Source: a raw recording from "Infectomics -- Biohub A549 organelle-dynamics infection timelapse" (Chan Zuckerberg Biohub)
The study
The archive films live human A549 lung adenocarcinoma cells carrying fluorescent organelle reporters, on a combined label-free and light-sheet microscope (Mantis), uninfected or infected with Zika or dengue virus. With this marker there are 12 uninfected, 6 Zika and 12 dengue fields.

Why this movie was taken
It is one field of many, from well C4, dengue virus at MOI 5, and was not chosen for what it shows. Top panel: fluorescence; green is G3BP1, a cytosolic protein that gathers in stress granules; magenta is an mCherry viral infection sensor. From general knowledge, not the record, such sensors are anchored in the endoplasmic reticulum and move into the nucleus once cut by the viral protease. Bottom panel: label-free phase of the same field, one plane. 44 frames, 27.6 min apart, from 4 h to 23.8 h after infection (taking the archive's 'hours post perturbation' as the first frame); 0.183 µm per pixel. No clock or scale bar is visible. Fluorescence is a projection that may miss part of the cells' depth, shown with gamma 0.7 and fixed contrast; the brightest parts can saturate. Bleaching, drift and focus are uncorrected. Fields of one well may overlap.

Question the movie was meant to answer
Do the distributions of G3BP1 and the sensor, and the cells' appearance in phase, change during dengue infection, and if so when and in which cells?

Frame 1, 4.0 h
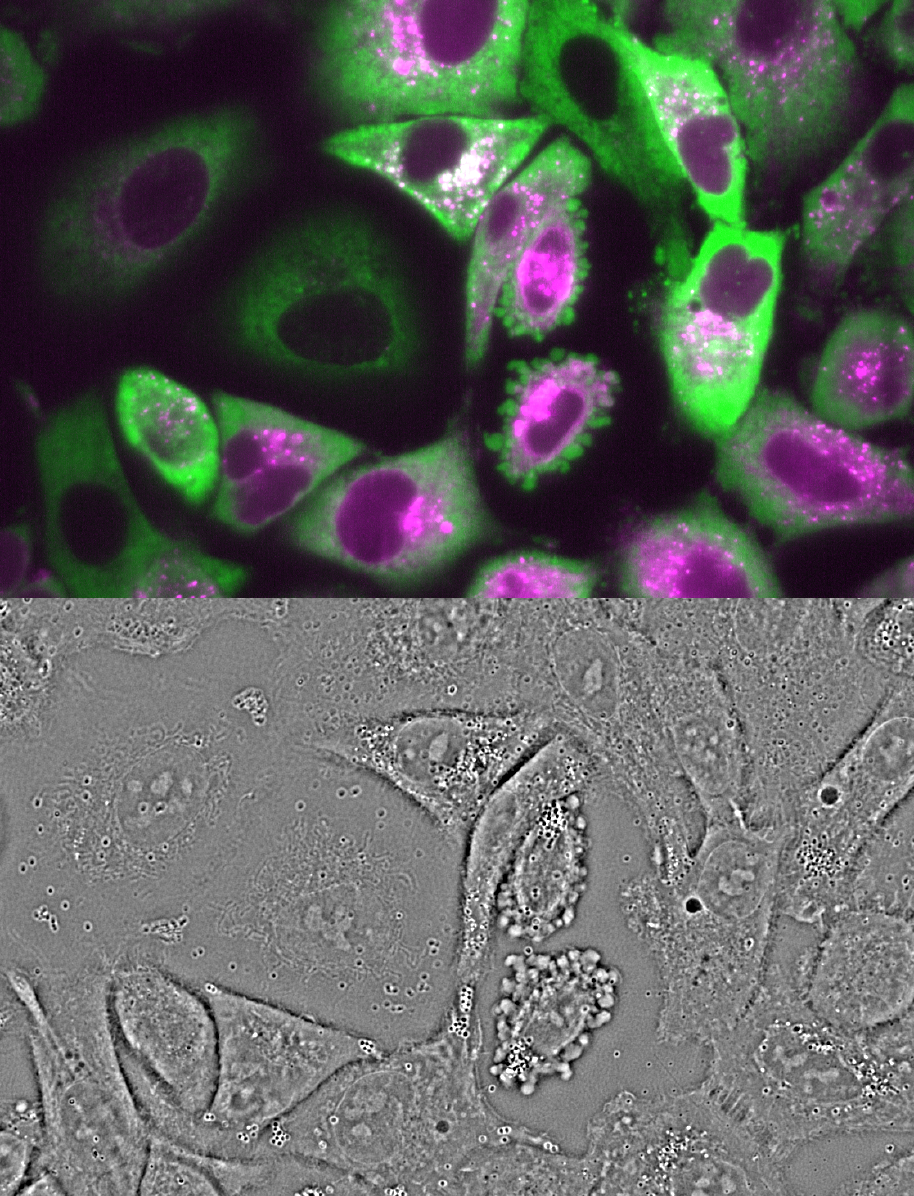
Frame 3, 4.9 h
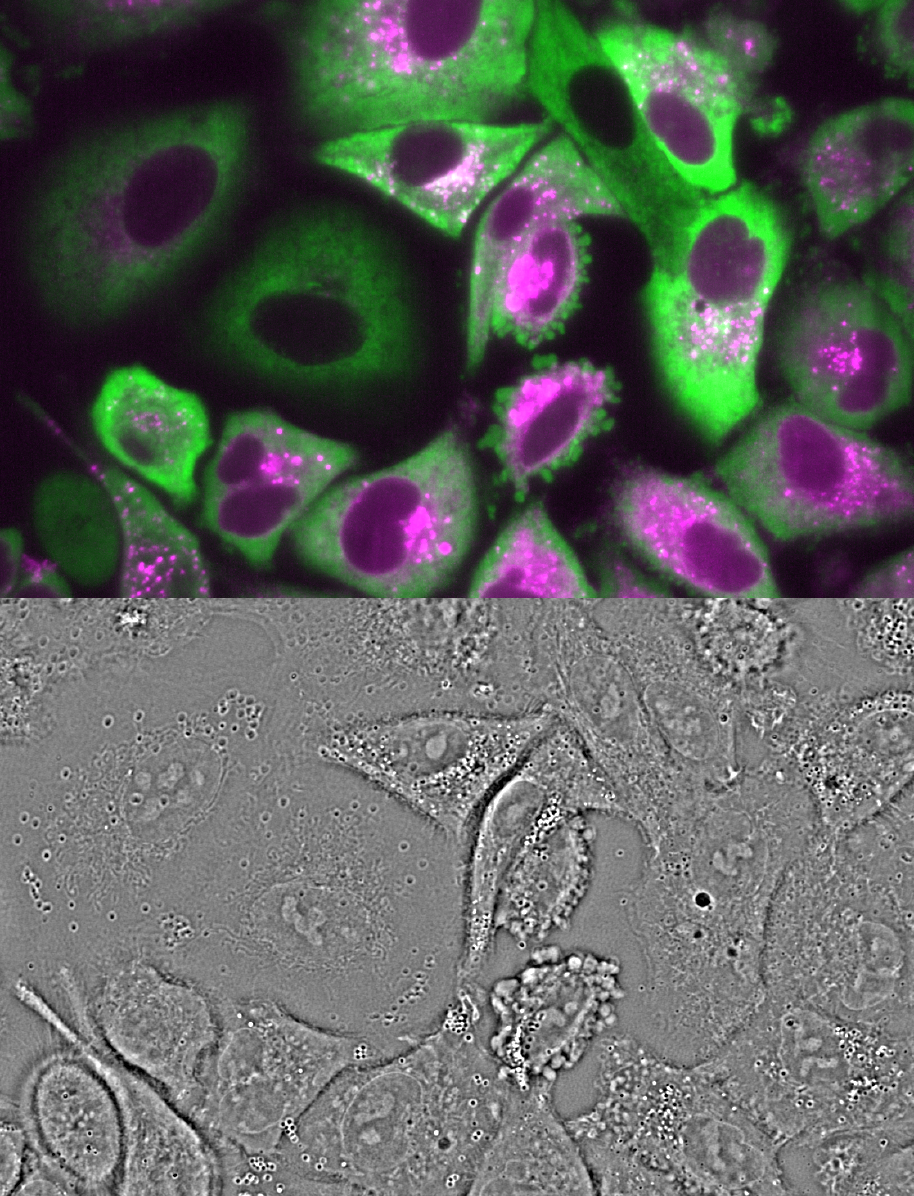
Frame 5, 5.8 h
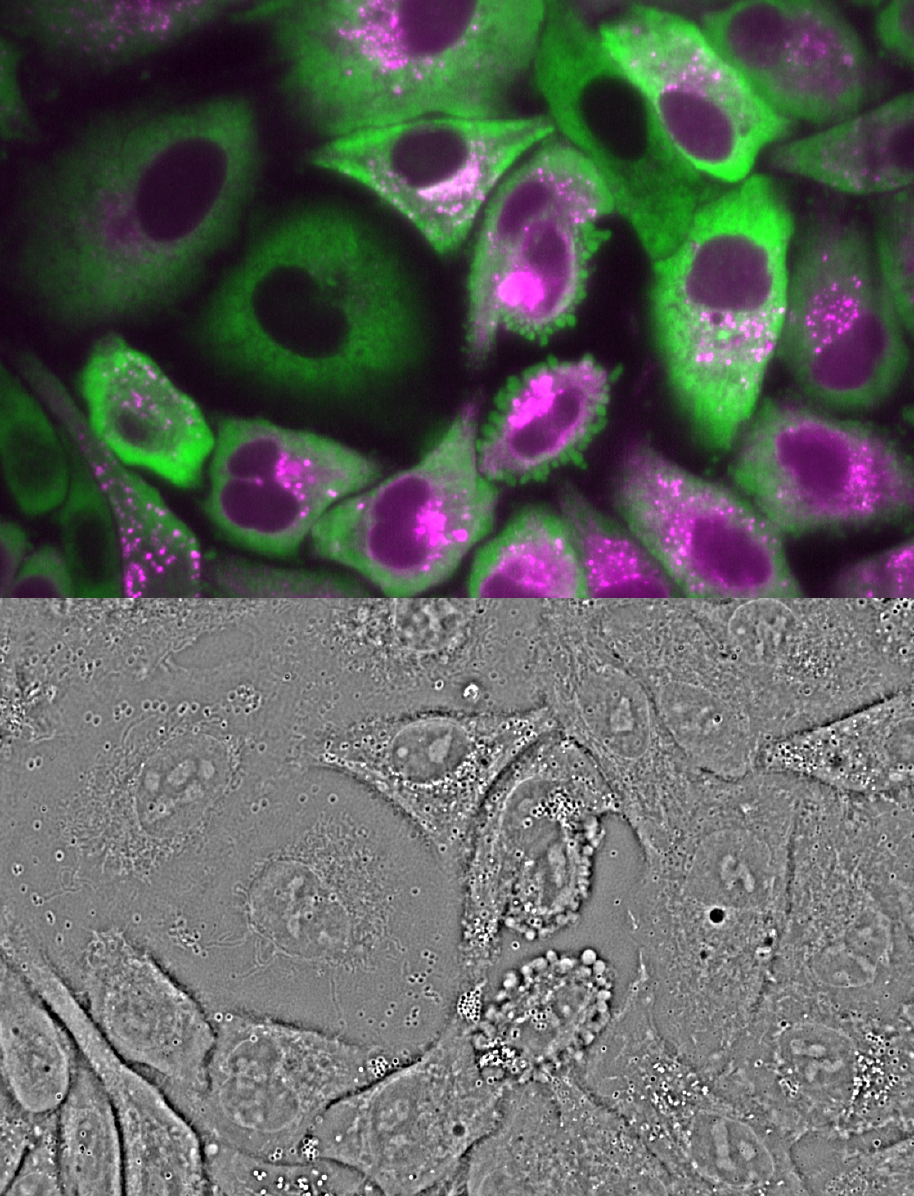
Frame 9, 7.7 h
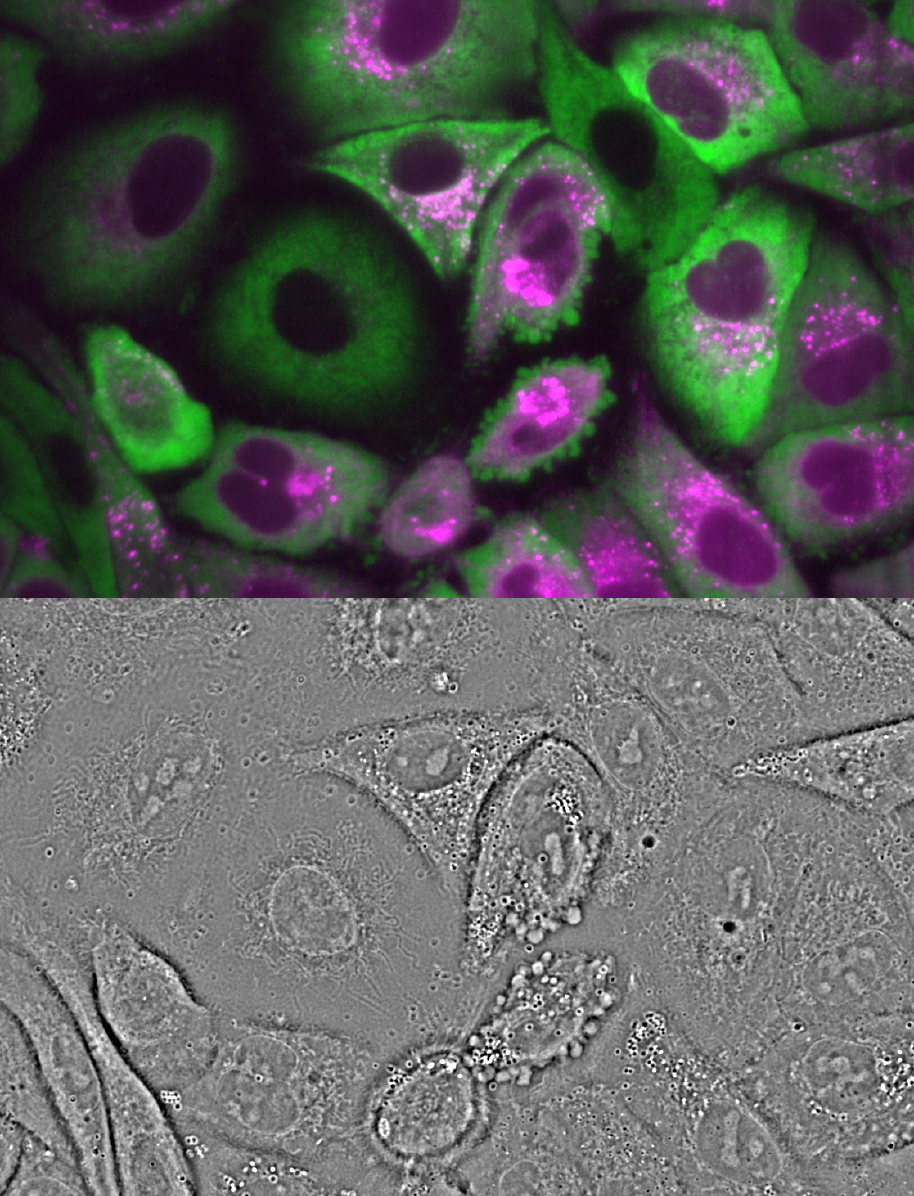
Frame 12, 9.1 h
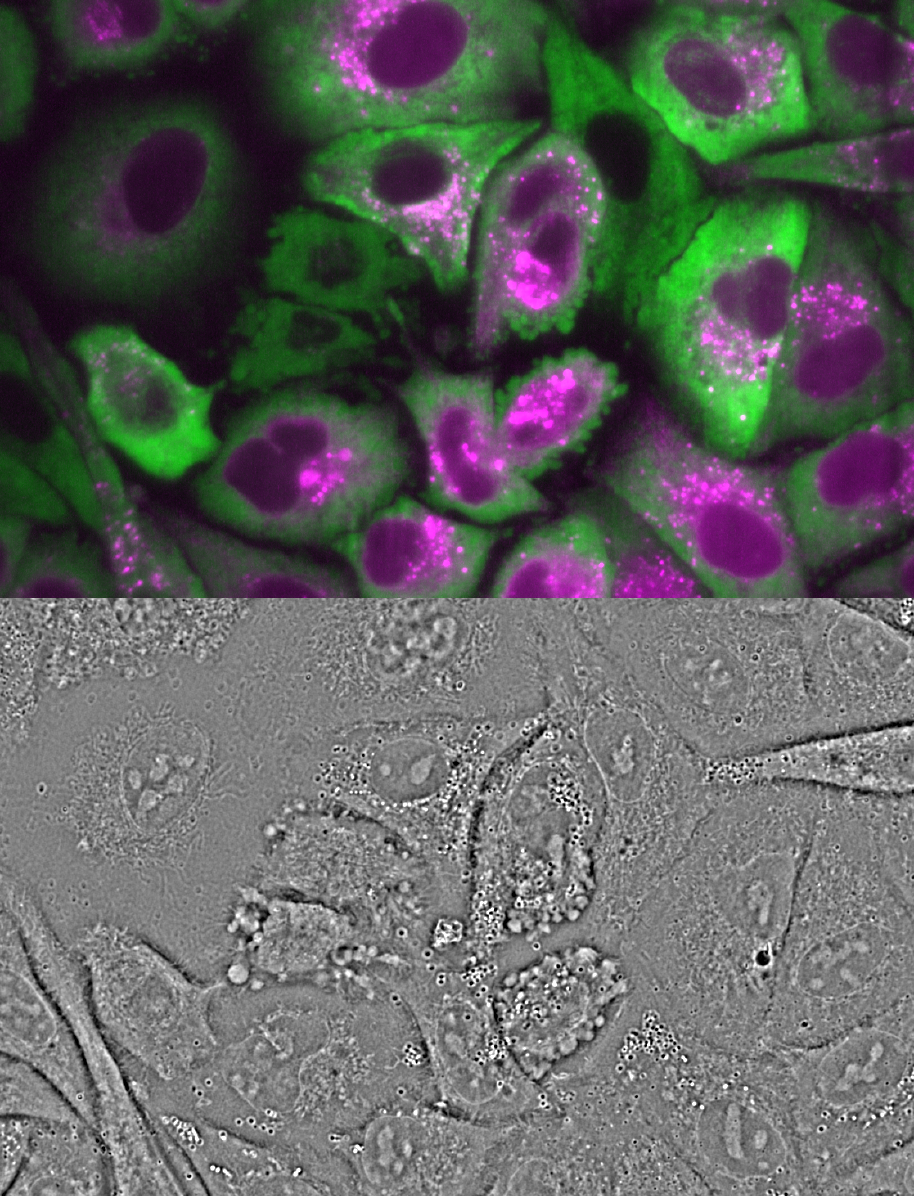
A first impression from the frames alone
Stalled or reversible cell-in-cell arrangement: a blebbing cell half enclosed by a neighbour, which it outlives. Seen: the upper cell blebs only along its free edge. At about 10.9-12.3 h and again at 17.8-18.3 h it becomes a smooth, sharply outlined oval that lies largely within the neighbour's outline. It then blebs again, and is smooth from 20.1 h. The neighbour collapses at 22.4 h and the compact cell survives. Established: in entosis a contractile, often blebbing live cell pushes into a neighbour and can be released alive. Inference: smooth phases could be deeper enclosure and blebbing phases partial release, rather than a cortical cycle of its own. Simple overlap is the main alternative, since one plane and a projection cannot show enclosure.

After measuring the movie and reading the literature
A blebbing cell beside, not inside, its neighbour
In a dengue-exposed culture one small cell switched several times between a bubbling and a smooth outline against a neighbour that later died; whenever it was smooth its lower edge still looked open, which argues against full burial in the neighbour, but the projected images cannot rule out partial tucking underneath.

The test that would settle this, reslicing the original volumes, could not be run. The films are a fluorescence projection and a single phase plane, and such data can create an appearance of enclosure from overlap or hide a thin covering layer. They are unlikely to have created the shape cycle itself, which appears in both channels.

That cycle is real, in one cell. The compact cell blebs along its free margin, is smooth at 10.9-12.3 h, blebs, is smooth at about 18.3 h, blebs, and is smooth from 20.1 h. Edge roughness is 0.04-0.08 µm in 13 smooth frames and mostly 0.2-0.5 µm otherwise. The second smooth episode rests on one or two frames. The neighbour collapses between 21.9 and 22.4 h; the compact cell survives.

The reader inferred that smooth phases are deeper enclosure. Against this, the lower edge borders dark, cell-free space in 13 of 13 smooth frames, and in frames 36-39 the gap between the cells opens into free space. By eye, overlap looks greatest while the cell blebs, when the neighbour's nucleus is bent round the other (frames 8-15, 28-29).

Several measures are weaker or go the other way. A deep gap line appears in 6 of 10 smooth frames but not in 17-19 or 32. Nuclear separation is larger when smooth (17.6 against 14.2 µm), but falls to 15.8 µm without frames 17-19 and overlaps blebbing frames 20-24. Green over the compact cell's nucleus exceeds that over the neighbour's in 7 of 10 smooth frames, so a thin cover is not excluded.

A second blebber below became mostly smooth from 16.4 h without visible enclosure. It was touching a neighbour by then and never cycled, so it shows that blebs can be lost without burial, not that isolated cells cycle.

Side-by-side contact with partial overlap is the simplest account, at about 70%. Shallow, abortive invasion during blebbing stays possible. Contractility or adhesion as the cause is untested, as is infection: the neighbour's nuclear sensor signal rose about twofold before it died while the compact cell's did not, but this is one pair.

Five other movies, sampled sparsely, held no cycling blebber (0 of 5). One of two uninfected fields held a nested-looking pair. The nearest paper opened describes adherent-cell entosis with bent outer nuclei and exit of 4 of 13 inner cells (PMC5624876); another describes blebbing invaders (PMC4091095). The record reports nothing on this. What remains is a single example with a probably ordinary explanation.

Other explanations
1. Partial, stalled entosis, or one cell indenting or slipping under the other, mainly in blebbing phases (8-15, 28-29). FOR: crescent-like neighbour nucleus; blebs at the outward edge. AGAINST: no complete surrounding rim seen; later clear side-by-side contact. About 20%.
2. Smooth phases as deeper enclosure, blebbing as partial release (the reader's inference). FOR: frames 17-19 lie largely within the neighbour's outline with a shallow gap, and the projection could miss thin cytoplasm. AGAINST: open lower edge in 13 of 13 smooth frames; gap open to free space in frames 36-39. About 7%.
3. Apoptotic blebbing of the compact cell. AGAINST: about 20 h survival and re-smoothing; the neighbour's death looks different. About 2%.
4. Focus or display artefact for the shape cycle. AGAINST: both channels agree and the two blebbers are out of step. About 1%.

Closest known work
PMC5624876 (opened, passages; nearest): entosis in adherent A431 and MCF7; inner cell in a vacuole, outer nucleus crescent-shaped; 4 of 13 inner MCF7 cells left the vacuole alive or intact enough to exit. Same: adherent tumour pair, bent neighbour nucleus. Differs: complete enclosure was shown by electron microscopy there; none is shown here.
PMC4091095 (opened, passages): the invading cell blebs extensively early in entosis, single bleb cycle about 2 min. Same: blebbing cell against a neighbour. Differs: MCF10A on a non-adhesive surface; here states last from under an hour to hours and no entry is seen.
PMC5010735 (not opened, abstract only): zebrafish progenitors alternate blebs and actin-rich protrusions; a lead, not a test.
PMC10778383 (not opened, abstract only): only a subset of HT1080 cells can be made to bleb.
Left as new: one example in one dengue-exposed A549 cell; no new mechanism. One search for dengue/Zika cell-in-cell found no match.

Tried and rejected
Counting bright blobs in phase failed to separate visibly blebbing from smooth frames because granules were counted. Radial edge tracing jumped into the dark nucleus in frames 17-19 and 32; replaced by outside-in column tracing. Green over the nucleus (median ratio to the neighbour's nucleus 1.20 smooth, 1.42 blebbing) is confounded by overlying granules and own cytoplasm. The gap-depth measure uses a fixed window and misses some visible gaps. The nested-looking uninfected pair has equally unresolved enclosure.

